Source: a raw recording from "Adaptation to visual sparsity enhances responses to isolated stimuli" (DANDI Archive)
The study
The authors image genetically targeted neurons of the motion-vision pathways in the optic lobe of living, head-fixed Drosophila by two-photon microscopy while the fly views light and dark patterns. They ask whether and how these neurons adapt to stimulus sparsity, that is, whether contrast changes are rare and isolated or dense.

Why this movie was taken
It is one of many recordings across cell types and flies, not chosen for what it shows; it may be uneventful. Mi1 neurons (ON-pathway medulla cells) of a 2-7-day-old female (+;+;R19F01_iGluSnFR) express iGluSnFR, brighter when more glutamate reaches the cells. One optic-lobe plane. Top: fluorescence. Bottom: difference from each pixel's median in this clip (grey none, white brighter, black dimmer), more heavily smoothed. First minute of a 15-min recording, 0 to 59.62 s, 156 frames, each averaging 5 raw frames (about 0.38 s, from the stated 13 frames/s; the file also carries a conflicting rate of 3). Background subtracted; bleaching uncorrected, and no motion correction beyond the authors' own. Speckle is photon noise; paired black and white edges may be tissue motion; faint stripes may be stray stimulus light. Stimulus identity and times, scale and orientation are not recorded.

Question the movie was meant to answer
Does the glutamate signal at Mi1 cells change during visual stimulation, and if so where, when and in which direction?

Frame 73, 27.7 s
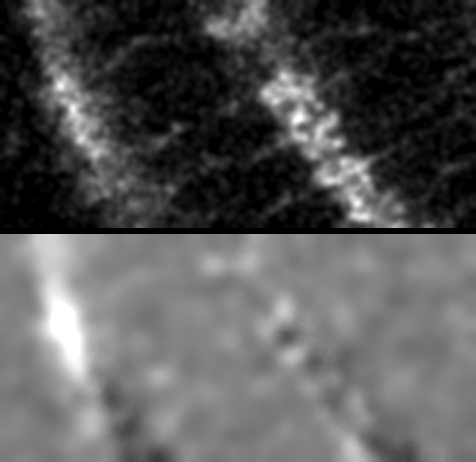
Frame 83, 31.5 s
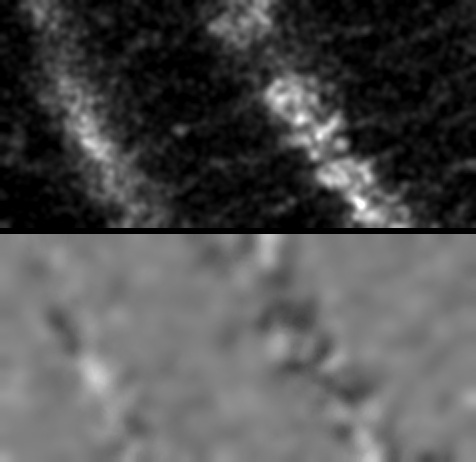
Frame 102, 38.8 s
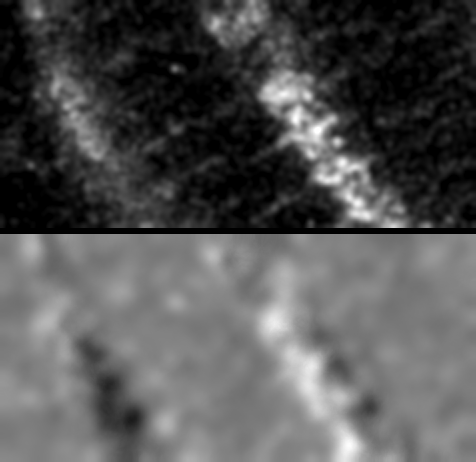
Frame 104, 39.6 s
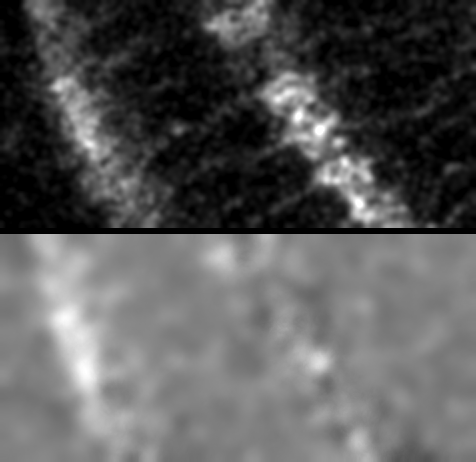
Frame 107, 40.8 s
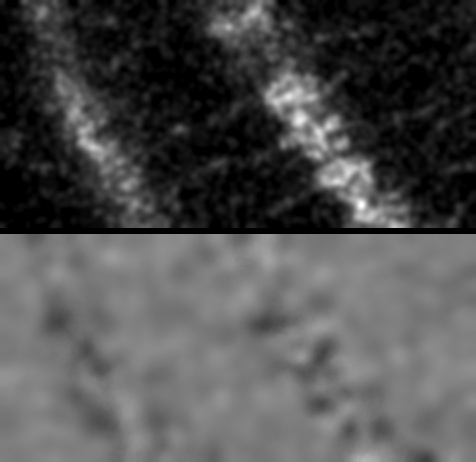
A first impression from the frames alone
Travelling waves of glutamate loss then gain that reverse direction between sweeps. Seen: at 27.3-28.1, 37.7-40.0, 46.9-48.1 and 53.1-56.2 s, suppression is followed by a gain that crosses neighbouring stretches of the layer in about a second. The first and last waves run one way and the middle two run the other. The arbors stay within about a pixel and keep their texture. Known: medulla columns map visual space, and L1 releases glutamate on dimming. Inference: light then dark edges cross the view, so glutamate input to Mi1 is local and retinotopic, with little spread between columns. A self-propagating wave is less likely because the direction reverses, but without a stimulus record it is not excluded.

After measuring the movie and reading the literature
Moving edges sweep glutamate along fly vision cells
In a living fly's visual system, glutamate around Mi1 cells drops and then jumps up in a front that crossed one cell layer in all four events of this movie, and because other flies show events at nearly the same moments, mostly in the same directions where direction can be read, the fronts most likely follow edges moving on the screen rather than waves made by the brain.

Mi1 cells are columnar neurons that receive an OFF-signalling glutamate input and respond to light. Neighbouring columns view neighbouring points, so an edge crossing the eye should appear as a glutamate front crossing the layer. Without a stimulus log, edge direction and speed cannot be tested; nor can darkness or L1 silencing.

The fronts are there. In 4 of 4 events the dim layer drops and then jumps, and the jump crosses in about half a second: down at 27.5 s, up at 39.4 and 47.5 s, down at 55.7 s. These are the four largest rises found blind after 19 s. Three keep their direction under every width, offset and segment choice tried; the first is less secure. The losses by themselves show no reliable order in this movie. Sideways movement is about a pixel and does not predict the signal, and the neighbouring band barely changes. Averaging five frames limits each sweep to one to three frames but would not invent reversals.

Other flies decide the cause. Blind timing matches 4 of 4 events in two iGluSnFR flies and 3 of 4 in a third. Of 16 events in four such flies, 7 have clear significant order and all 7 match the main movie; none clearly opposes it. The GCaMP fly matches in 4 of 4. Stray light gives a rough stimulus monitor: off-tissue noise pulses together across flies every 2 s at 4-18 s, and the layer dips with light in 3 of 5 iGluSnFR flies. That fixes the sign in those three: loss means light, gain means dark.

Several results go the other way. One fly (other6) shows no clear fronts and tends to brighten with light; another has a weak flash relation. The noise does not time individual fronts after 19 s, and the GCaMP fly's first calcium rise begins about three seconds before the glutamate dip seen elsewhere. So 'stimulus-driven' is well supported, while 'light then dark edges' remains inference. Local column-by-column input, limited spread and L1 as the source are untested.

The nearest work opened, PMC6845231, showed the same sign in Mi1 layers M1 and M5 with full-field flashes. What remains new is its spatial, reversing form, which retinotopy predicts. The source paper could not be found.

One loose end is the second arbor band, 7-8 times less modulated in four flies, though M1 and M5 are both reported to respond. Aligning all 15 minutes to the stimulus log, with layers identified, would settle both points.

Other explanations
1. Self-propagating internal wave: about 0.03. For: it travels. Against: times shared across 3 other iGluSnFR flies, 7 of 7 clear signs shared. A wave triggered by each stimulus, then spreading internally, is harder to exclude: about 0.03 more; direction reversal argues against it.
2. Tissue or axial motion: about 0.02. For: about 1 px shifts and paired edges on the right band. Against: wide averaging and all offsets keep the order, 19-29% gains in one layer only, texture kept. Stimulus-locked axial motion was not measured directly.
3. Stray stimulus light or background subtraction: about 0.02. For: off-tissue noise and rectified off-tissue intensity follow the light (r=0.70 and 0.76 with GCaMP flash timing in main and other2); off-tissue mean weakly follows the layer (r=0.16-0.48). Against: light makes noise rise while the layer dips in 3 of 5 flies; off-tissue means vary only 0.5-0.7 raw units.
4. A glutamate source other than L1, within the main reading: about 0.25. For: the layer is unidentified, and the other band is 7-8 times less modulated in four flies. Against: PMC6845231 saw only weak increases to both ON and OFF in M9/10.

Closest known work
PMC6845231 (opened, passages read): Mi1 iGluSnFR during 5 s full-field flashes. Same: glutamate falls at ON and rises at OFF in M1 and M5, opposite to Mi1 calcium. Differs: glutamate was tested there with full-field flashes, moving edges with T4/T5 calcium; M9/10 showed weak increases to both. Left as new: a position-time view of signed fronts that reverse between events, expected from retinotopy.
PMC8891015 (not opened, abstract only): electrophysiology of T4 and its columnar inputs.
PMC6079023 (not opened, abstract only): optogenetic L1 stimulation lowers Mi1 calcium.

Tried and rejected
Shear-and-sum slope fit discarded: interpolation favours zero slope, and it returned zero for many visible sweeps. Whole-movie correlation of the layer with GCaMP is weak (-0.13 to -0.33; +0.56 in other6), so it is not primary evidence. My earlier statements that other6 merely lacks a flash response, that all other flies show the flash relation, and that the second band is tenfold weaker were wrong or too strong; corrected here. Layer identity could not be settled from dim-contrast means. Checks used.

